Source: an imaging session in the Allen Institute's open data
# What inhibitory neurons in visual cortex do between pictures

In the upper layers of this mouse's primary visual cortex, nearly a third of the inhibitory neurons begin to rise while the screen is blank. They climb through the grey gap between flashed pictures and turn down soon after the next picture arrives. The gap is always the same grey, yet their activity in it differs about threefold depending on which picture is being repeated, and most of them favour the same picture. When the pictures stopped at the end of the hour, these cells rose far above anything they had sustained during the task and stayed there for the remaining 20 s.

A second, mostly deeper population responds to the pictures themselves. It doubles its response when the picture changes, even when the mouse runs on and ignores the change.

## The circuit and the experiment

Other work divides cortical inhibitory neurons into a few families. Parvalbumin (PV) cells give fast inhibition near the cell bodies of excitatory neurons. Somatostatin (SST) cells inhibit dendrites. Cells containing vasoactive intestinal peptide (VIP) are concentrated in the upper layers and mainly inhibit SST cells, which inhibit them in return. Layer 1 adds neurogliaform and related cells. Here the calcium indicator jGCaMP8s was expressed across inhibitory neurons in general, so they can be compared at the same moments. The price is that no cell's family is known, and every family name attached to a cell below is a guess.

The recording holds 499 cell bodies in eight planes, from 35 to 328 µm deep, beneath one patch of cortex 400 µm wide. Each plane was sampled about 11 times a second. Activity is given as the percentage rise of fluorescence over a cell's baseline (ΔF/F), and differences between such values as points. The neuropil, the mesh of fibres around each cell, has been subtracted unless stated otherwise. There was no record of the pupil or eye position.

The mouse, a four-month-old female, was still in training on a change-detection task. One of eight natural pictures flashed for 250 ms, followed by 500 ms of grey, in a series of typically 16 flashes. Then another picture took over, and a lick within 750 ms earned water. Premature licks postponed the change. The hour held 4,803 flashes and 244 changes, and no flash was ever left out.

She ran for 86% of the session, typically near 37 cm/s, and braked to a halt in order to lick. Her score of 106 rewards from 239 scored changes understates what she saw, because on 67 of the 133 misses she licked just too late, between 0.75 and 1.2 s. Her feet were the better report. She halted after 76% of the changes she met while running, against 14% of comparable repeats. Her speed had halved by 250 ms whether or not the lick then came in time.

## Inhibitory cells take turns

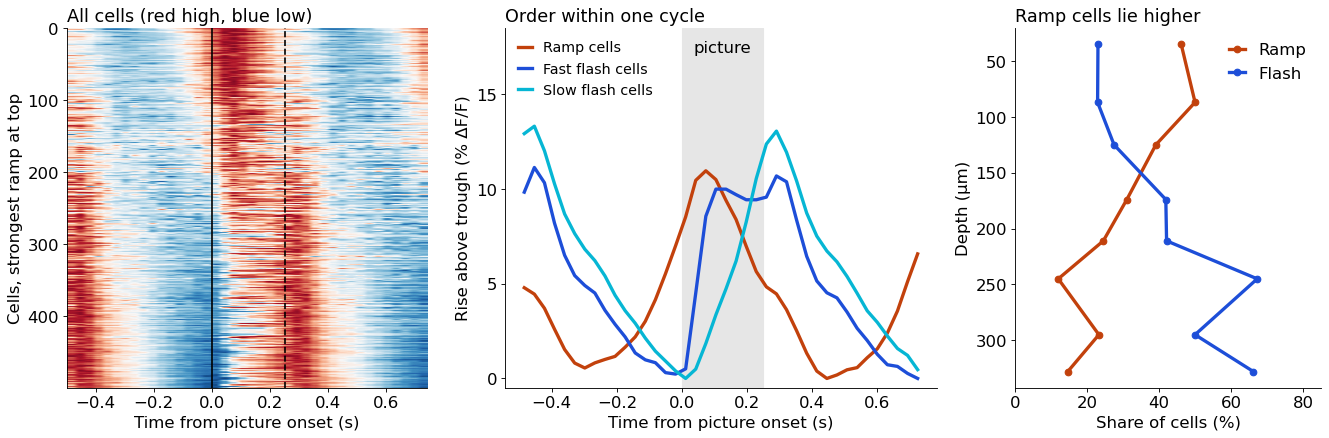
**1. Many superficial cells rise before each picture.** During steady running, 150 cells (30%) gained activity late in the grey gap. I call them ramp cells. Their average began to climb about 290 ms before the picture, peaked less than 100 ms after it appeared, and fell while it was still on the screen. Another 214 cells (43%), the flash cells, faded through the gap and rose with the picture. The remaining 135 lay in between, so the two groups are the ends of a continuum. A cell's place on it was stable, with a correlation of 0.98 between separate halves of the trials. Scrambled picture times produced at most six apparent ramp cells.

Ramp cells made up 45% of the cells at 35–125 µm and 17% at 245–328 µm. Flash cells went the other way, from 25% to 61%. At 87–174 µm ramp cells were also smaller, 11.8 µm across against 13.4 µm, though not in layer 1 or the deep planes.

The mouse's speed rose and fell slightly with the flashes, but acceleration did not make the ramp, which was at least as steep in gaps when she was slowing. About three-quarters of the ramp cells still ramped reliably with the neuropil left in. The ramp gained 4.2 points in 200 ms while she ran, and only 1.6 while she stood still, usually to lick.

Identified VIP cells ramp in this way between familiar pictures in the same task (Garrett and colleagues, eLife, 2020). Together with their depth and size, this suggests that many ramp cells are VIP cells. But 18 of the 39 cells in the layer 1 plane also ramped, and VIP cells are normally a minority there. The behaviour may therefore extend across families.

**2. Flash cells are recruited in a repeatable order.** Half of the flash cells (107) reached half their peak within 90 ms, typically at about 60 ms. Another 75 took more than 130 ms, typically about 170 ms, and went on building until the picture ended. The order held across halves of the trials (correlation 0.82). By the picture's end both groups were similarly choosy, their weakest picture evoking about a quarter of the response to their best. A second small rise followed the picture's disappearance in 24 cells, 21 of them fast.

Flash cells in the two deepest planes reached half their peak at about 70 ms, and those at 87–174 µm at about 130 ms. These differences need some caution, because the neuropil itself responds fast. With it left in, the gap between fast and slow cells shrinks from about 115 ms to about 40 ms.

The sequence fits known synapses. PV cells receive strong, quickly depressing excitation and respond early. SST cells receive excitation that strengthens with repeated spikes, and join later. Differences in how cells handle calcium could also contribute.

## The picture sets the level of the gap

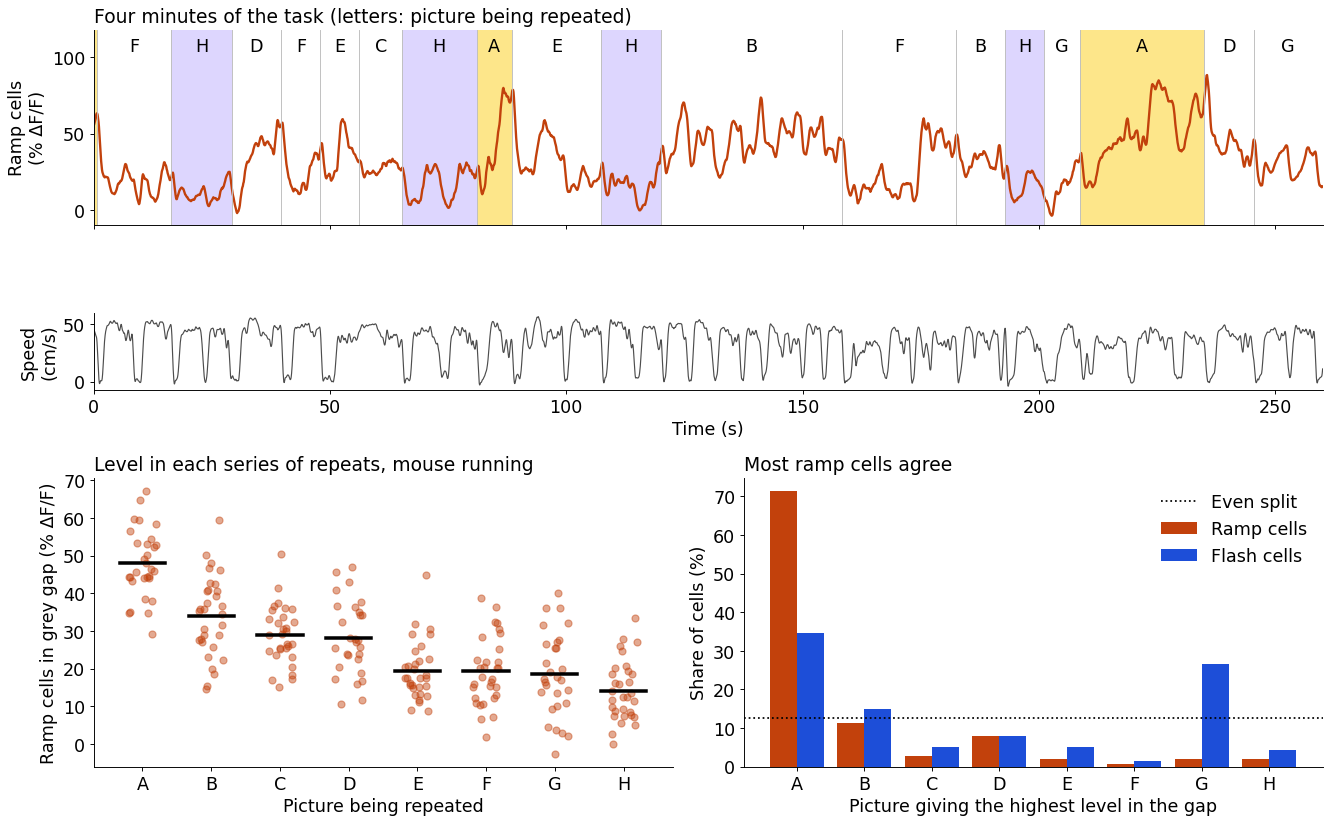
**3. Ramp cells share one ranking of the pictures.** I letter the pictures A to H by the ramp cells' activity in the gap. During repeats of A (number 62 in the Allen picture set) that activity averaged 48% ΔF/F. During repeats of H (number 61) it averaged 14%. The difference persisted for as long as the picture kept returning. Slow calcium makes the ramp look like a ripple on this level, but the firing inferred from it swung about threefold within each cycle, as much as between A and H.

The cells largely agreed. Picture A gave the highest level in 107 of the 150 ramp cells (71%), where an even split would give about 19. Two ramp cells' profiles across the eight pictures typically correlated at 0.59, even when taken from different trials. Two flash cells' profiles correlated at only 0.16, although each flash cell's own profile was just as reliable. The flash cells divide the pictures among themselves, whereas the ramp cells behave more like a single dial. The preference for A was just as common among the in-between cells, however, and held in 55% of all cells.

Picture identity explained 56% of the variation in ramp-cell level across 241 series of repeats, and never more than 11% when the labels were shuffled. Running speed explained 3%, and averaged 39–41 cm/s for every picture. Allowing for speed, time in the session and time since the last lick left the difference between A and H intact. Nor is it simply leftover calcium from the flash, since the firing inferred late in the gap was 2.8 times greater under A than under H.

VIP cells are known to prefer weak stimuli and to be suppressed by high contrast, with SST cells tuned the opposite way (Millman and colleagues, eLife, 2020). My guess is that A offers little contrast to the part of the visual field that this patch serves, and so does little to hold the ramp cells down. The pictures were not available to check this, and the support from the other cells is mixed. Picture A did evoke the smallest rise in flash cells. But across all eight pictures, a larger flash response went only weakly with a lower ramp level (correlation −0.28, well within chance). A picture-dependent change in pupil size or arousal also remains possible.

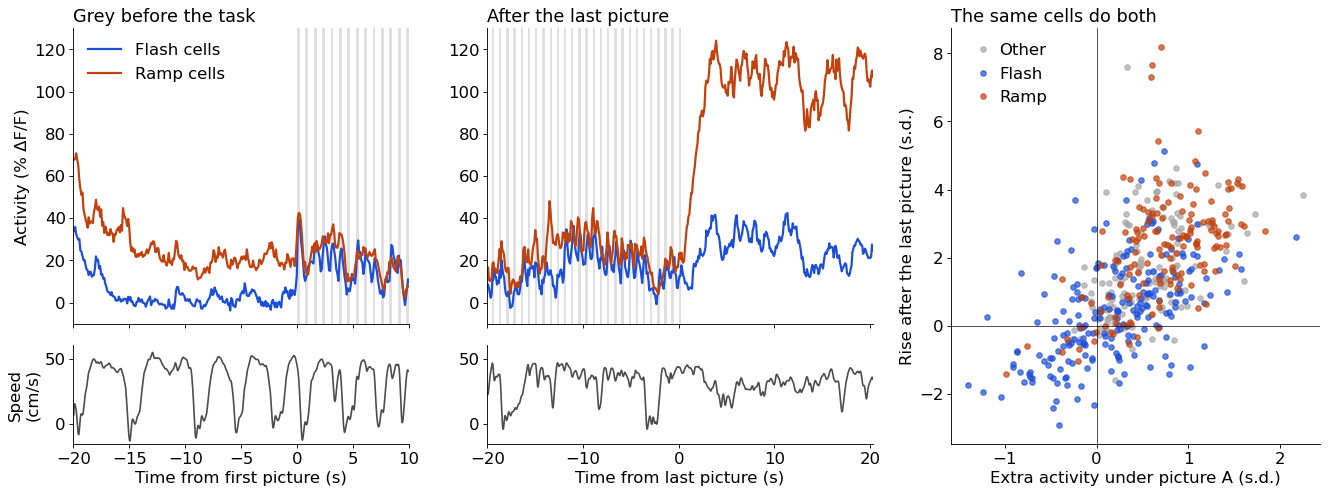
**4. When the pictures ended, the ramp cells kept climbing.** After the last flash, the ramp simply continued past the moment when the next picture was due. Inferred firing tripled within about a second, and the slower fluorescence reached a plateau in about 3.5 s. From 2 s after the last picture until the recording ended at 20 s, ramp cells averaged 106% ΔF/F, against 28% over the preceding five minutes. Their highest average over any equally long stretch of the task had been 66%. Of all 499 cells, 200 exceeded their own record for the hour, including 95 ramp cells. Flash cells rose much less, from 17% to 27%, and 85 of them fell.

The mouse was running at about 30 cm/s, close to her 26 cm/s of the preceding minutes. The surge belonged to the cell bodies, whose uncorrected fluorescence rose by 47 points while the neuropil around them rose by 13.

The cells that surged were largely those that favoured picture A. Across all cells the two effects correlated at 0.60, and at 0.51–0.73 within each plane. Preference for H predicted the opposite (−0.41). To this circuit, repeating A looks like a partial version of showing nothing.

The simplest account is that ramp cells have a steady drive, and that each picture knocks them back by an amount that depends on its content. Half a second of grey allows only part of the recovery. On this view the ramp needs no clock predicting the next picture. Electrical recordings in this task likewise find that firing ramps straight through an omitted picture (Nitzan and Buzsáki, Science Advances, 2025).

One result does not fit simple release. In the 20 s of grey before the task, ramp cells began above 60% but settled at only 20%. The mouse's average speed was similar, although she stopped to lick every few seconds then and never after the task. Equally frequent stops during the task cost only about 4 points, so a blank screen and running are probably not enough. Perhaps the drive builds up over an hour of stimulation, or the loss of an expected picture arouses the animal. The ending also happened only once. About 1.5 s after the last picture, activity stepped up abruptly in every plane, which could mark an unrecorded event on the screen or the rig. The ramp cells had already climbed from 19% to 51% by then, but the plateau may owe something to it.

## Seeing a change and acting on it

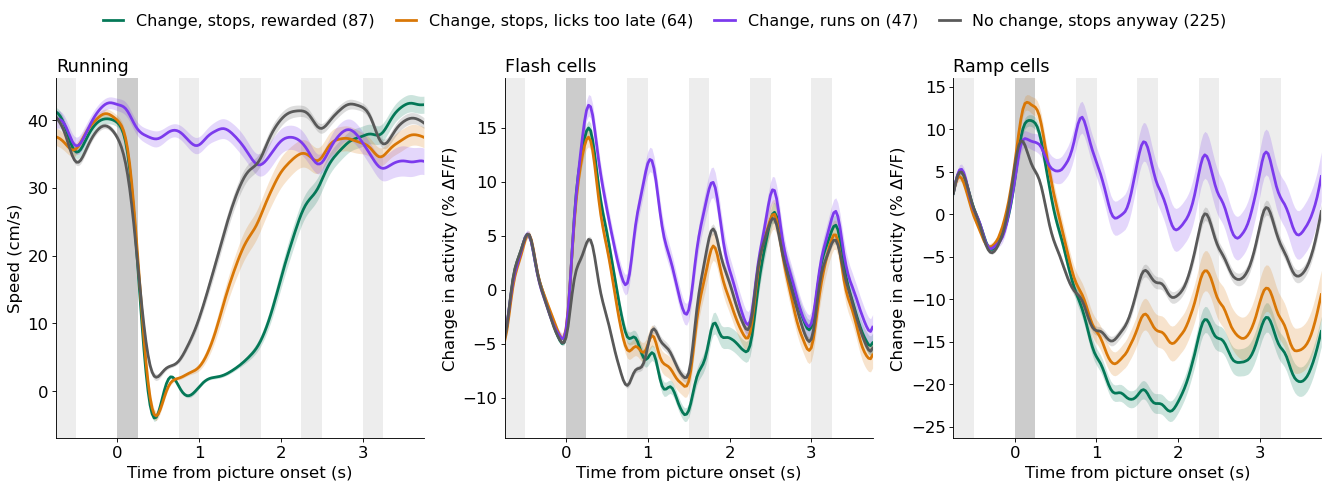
**5. Flash cells signal a change even when the mouse ignores it.** The mouse's errors separate seeing from doing. Among changes met at a run, she stopped and was rewarded on 87, stopped but licked too late on 64, and ran on without licking on 47. She also stopped and licked after 225 flashes on which nothing had changed.

A new picture raised flash cells by 16.6 points, twice the 8.3 points that the same picture evoked as a repeat. The enhancement was reliable in 84% of flash cells. It also appeared in 75% of ramp cells, which stayed up through a new picture instead of turning down. It lasted essentially one flash. When the mouse kept running, the flash cells' inferred firing was 2.2 times its usual value on the first showing and 1.1 times on the second.

The extra response of flash cells was 8.3 points when she stopped and 8.7 when she ran on. When she stopped for no change, there was none (−0.4). On single trials, the pattern across all cells in roughly the first 150 ms identified 83% of the ignored changes and 89% of those she acted on. It mistook 5% of ordinary repeats and 8% of false stops for changes. Her failures were also lopsided. She stopped for only 3 of 22 changes to picture C, but for 25 of 27 changes away from it. Yet changes to C gave flash cells an entirely ordinary extra response of 8.8 points.

The ramp cells may carry a trace of the decision. Allowing for which pictures were involved, they responded 2.6 ± 1.0 points more when she stopped than when she ran on, and they gained 1.5 points on false stops. This could reflect the start of the braking itself. The corresponding difference in flash cells, 1.5 ± 0.8 points, was uncertain but not clearly smaller.

The likely mechanism of the change signal is adaptation. Repeats weaken the excitatory pathways that carry one picture, and a new picture arrives through fresh ones. Inhibitory cells pool many excitatory inputs and would register the difference. In this partly trained animal, most ignored changes had reached visual cortex in good order. The failure probably lay in how other areas used the signal.

**6. Stopping to lick turns most of the inhibitory network down.** Within about a second of a false stop, with neither a new picture nor water involved, 356 cells (71%) lost activity. Ramp cells fell from 30% to 17%, and flash cells from 14% to 8%. Rewarded stops affected the same cells in nearly the same proportions (correlation 0.91). The flash that arrived during a stop evoked only about a quarter to a half of the flash cells' usual inferred firing.

A small shift of focus during braking cannot be excluded, but the cells dimmed by only about 9% in uncorrected fluorescence, too little to erase so much of a visual response. A minority of 78 cells rose at stops. Only 14 of these still rose reliably with the neuropil left in, so the others may be products of subtracting a falling background. Nine of the 14 lay at 125–174 µm.

Running is known to raise the activity of VIP, SST and PV cells together during visual stimulation (Pakan and colleagues, eLife, 2016). The broad fall here is probably the withdrawal of that drive, seen on the scale of a single second. Braking and licking went together in this mouse, so their contributions cannot be separated.

**7. Water did not excite the ramp cells.** The late licks provide a close control for reward, with the same kind of change and the same braking but no water. In the first half second or so after water arrived, allowing for picture and speed, only about five cells were more active than on unrewarded stops, none of them ramp cells, and about 20 were less active. Nor did the ramp cells rise over the following second.

What followed reward was a long lull. Between 3 and 4.5 s after a rewarded change, the mouse was back at 41 cm/s and flash cells had recovered. Ramp cells were still at about 16%, half their level before the change (three-quarters in inferred firing), and only approached that level after 5 to 6 s. They stood 6.1 ± 1.7 points lower than after unrewarded stops, allowing for picture, speed and starting level. Rewarded stops also lasted longer, so the lull may reflect the longer pause and not the water itself. Either way, ramp cells follow something slower than the legs.

This contrasts with the finding that reward activates most VIP cells across the cortex early in the learning of an auditory task (Szadai and colleagues, eLife, 2022). The ramp cells may not all be VIP cells. It is also possible that a well-expected drop of water has little effect on them, or that the loss of running drive hides it.

## What this suggests

In this one patch of one mouse, the inhibitory population carried two kinds of signal. The deeper flash cells gave a brief, picture-specific report that doubled for something new and was nearly indifferent to the coming decision. The superficial ramp cells rose in each gap to a shared level, set by the recent picture, lowered for seconds by a stop, and highest when the pictures ceased.

If the ramp cells are mostly VIP cells that release excitatory neurons from inhibition, that level could be a gain control, turning the cortex up when its recent input has been weak. That is a guess, since no excitatory cells were recorded. It makes two testable predictions: the ramp cells' ranking of the pictures should follow local contrast, and a patch of cortex that views a different part of the same pictures should rank them differently.

